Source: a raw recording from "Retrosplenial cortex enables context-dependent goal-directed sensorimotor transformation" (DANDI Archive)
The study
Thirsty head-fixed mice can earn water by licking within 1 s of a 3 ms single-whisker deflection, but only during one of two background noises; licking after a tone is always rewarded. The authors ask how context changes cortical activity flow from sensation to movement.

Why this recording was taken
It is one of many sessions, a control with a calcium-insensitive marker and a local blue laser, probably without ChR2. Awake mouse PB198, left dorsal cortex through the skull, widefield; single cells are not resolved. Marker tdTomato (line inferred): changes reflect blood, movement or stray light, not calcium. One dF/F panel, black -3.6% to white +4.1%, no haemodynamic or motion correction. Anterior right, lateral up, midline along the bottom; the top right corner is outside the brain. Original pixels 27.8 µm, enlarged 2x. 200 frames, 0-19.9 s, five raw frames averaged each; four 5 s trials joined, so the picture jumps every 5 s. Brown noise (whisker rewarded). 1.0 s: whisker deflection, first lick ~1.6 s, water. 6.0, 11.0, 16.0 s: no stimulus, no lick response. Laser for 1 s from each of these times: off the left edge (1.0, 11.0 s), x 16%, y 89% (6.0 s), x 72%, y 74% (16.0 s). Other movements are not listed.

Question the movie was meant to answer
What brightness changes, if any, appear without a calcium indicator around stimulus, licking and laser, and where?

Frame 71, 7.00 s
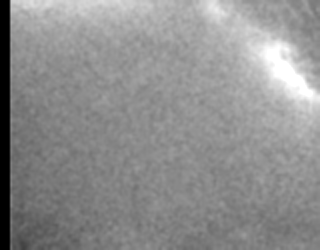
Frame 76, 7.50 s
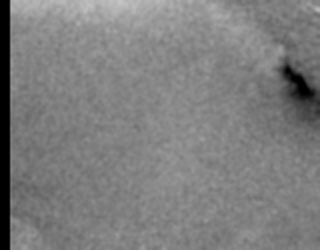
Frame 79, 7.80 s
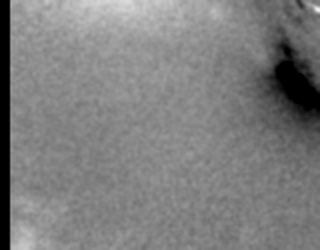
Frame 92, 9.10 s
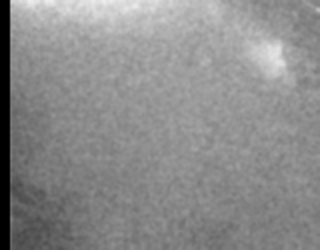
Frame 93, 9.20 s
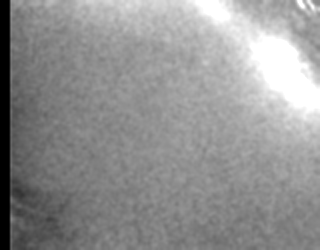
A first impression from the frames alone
Recurring frontal waveform: brief dark dip, bright overshoot, slow fade. Frames and notes: a dark or dimming step is followed within about 0.1-0.4 s by a strong bright phase at 4.7-4.8, 5.8-6.2, 7.5-7.6, 9.1-9.2, 12.5-12.8, 14.0-14.4 and 17.8-18.2 s. Several bright phases then fade over about 0.5-1 s (6.2-7.4, 9.4-9.9, 18.2-19.3 s). Repetition of this order suggests one stereotyped action with a fast push, a rebound and a slow return rather than random jitter. The slow return could be posture, or viscoelastic or pressure-related brain relaxation; in other work on head-fixed mice, body and abdominal muscle contraction has been linked to brain displacement. The 7.5-7.8 s bout dips again after its flash, so the order is not absolute.

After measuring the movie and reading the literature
Front-edge flashes show no proven fixed order
In a mouse whose brain marker does not report activity, the front edge of the picture darkens and then flashes seven times in this clip, but in four other clips a dark phase follows a flash about as often as it precedes one, so the likeliest cause is ordinary movement and not one repeated gesture.

The tests that would settle the cause, registration of raw frames and alignment to body, jaw or abdominal movement, could not be run on these files. What follows separates what is seen from what is inferred.

The mouse carries a fluorescent protein that does not report calcium, so swings at the frontal rim should not be neural calcium. The first reader saw a fixed sequence, dip, overshoot, slow fade, and proposed one stereotyped action.

All seven listed episodes are in the pixels as a low value followed by a high one. Their shapes differ: the 9.1 s dip is very small, the 12.5 s one is a dimming over about 0.6 s, the 14.0 s one pauses midway, and the 17.8 s rise has two steps. At 7.6-7.8 s the order reverses. Dips precede 7 of 10 detected flashes and follow 2 of 10; the first count beats randomly shifted timing (2.0 expected). But before against after is not a significant difference (p=0.18), and the less clipped flank gives only 6 against 3 of 12.

The sequence does not generalise. In four other calcium-insensitive clips, two from this mouse, a dip came before 18 and after 15 of 43 flashes (10 and 9 of 33 at the stricter threshold). Dip-first counts were above the shift null in two of these, but so nearly were dip-after counts, which suggests alternation in bouts and not a fixed order. This clip is not significantly different from the others (p=0.27), so neither a special bias here nor its absence is proved. Slow fading is not uniform: time constants run from about 0.15 s to above 1 s, one fade is linear, and others end abruptly.

What is steady in five of five control clips is a mirror-image pattern: upward and downward steps have nearly the same map with opposite sign, and their size goes with change in the corner outside the brain (r 0.55-0.80). Movement at a steep brightness boundary predicts this; so would stray light from moving tissue or hair. Against a simple whole-field shift, central texture does not follow the edge, and the opposed change at the posterior-medial corner is clear only in this clip. Fast sign reversals argue against blood, and timing against the laser.

Processing matters: splicing makes the jumps at 5, 10 and 15 s, clipping flattens peaks, and five-frame averaging can merge or hide events shorter than 0.1 s. Percentile subtraction shifts levels but cannot create order.

The passages read in the paper do not describe single-trial edge swings. Brain movement during locomotion, chewing and licking is already described (PMC12119086). I regard this as probable movement artefact, a caution about frontal-edge pixels in these two mice.

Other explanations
1. Stereotyped push-rebound-relaxation (reader's reading): 5%. For: 7 of 7 listed episodes low-then-high; 7 of 10 detected flashes preceded by a dip. Against: 18 v 15 of 43 in four other clips; dips of 0.1-0.6 s; decay tau from 0.12 to 1.2 s; reversal at 7.6-7.8 s.
2. A dip-first bias limited to this clip or behavioural state, in addition to the main explanation: 20%. For: shift null. Against: direct before/after test p=0.18, difference from other clips p=0.27. Too few events to settle.
3. Viscoelastic or pressure relaxation behind some slow fades: 10%. For: exponential beats line at 18.3-19.9 s, tau about 1 s. Against: other fades linear or much faster; no pressure or force record; a relaxing posture fits equally.
4. Stray light from moving fur, hair or tissue outside the brain, without brain displacement: 15%, overlapping with the main reading. For: coupling to the corner; fine curved lines, possibly hairs, cross the field in rec_16214361. Not testable with these files.
5. Local blood change: under 5% for fast swings. Against: swings of 3-7% within 0.1 s with sign reversal.
6. Laser or stimulus light: under 3%. Against: dip starts at 5.8 s, before the 6.0 s laser; no edge step at 11.0 or 16.0 s; present in rec_16214361, which lists no laser.
7. Display or splice: explains the jumps at 5, 10 and 15 s and flat tops, not the within-trial order.

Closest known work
Nearest: PMC12119086 (passages opened): GFP-only mouse cortex, two-photon and widefield; states that body movements move the brain relative to the skull, with locomotion onset, chewing and licking (masseter) the strongest drivers. Same: activity-insensitive fluorophore, movement as a source of false signal. Differs: the authors argue most of their GFP change is haemodynamic, not motion; no frontal-rim waveform. Left as new: only the description of edge swings in these clips, not a mechanism.
PMC7318612 (passages opened): z-motion of several microns makes small structures brighter or dimmer; breathing, locomotion and licking move the brain. Differs: two-photon synapses.
PMC8802326 (passages opened): fidgeting and posture in head-fixed mice; mainly neural/haemodynamic.
PMC11136495 (passages opened): movement artefacts depend on limb push and headpost mounting; two-photon.
The abdominal-contraction work mentioned by the reader was not found in four searches and is not relied on.

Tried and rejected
First slope script failed on a format error, rerun as a check. Skewness of increments as a fast-rise/slow-fall test gave 1.3 in both other PB198 clips, but about 0 in the main edge trace, -0.9 in its flank, and -5.0 and 0.04 in PB197: no consistent sawtooth. The frame-to-frame share of small falls exceeded small rises in main (0.43 v 0.17) and three other controls, which favours slow fading, but it did not survive the step-triggered test. A step-triggered decay from local maxima is biased towards decay and not used; its step counts did show a dip before 4 of 4 main up-steps. Exponential fits on the clipped edge box were mostly unconstrained. Tilt as a general account was dropped after a check. The calcium movie is a weak negative: different mouse and display scale.

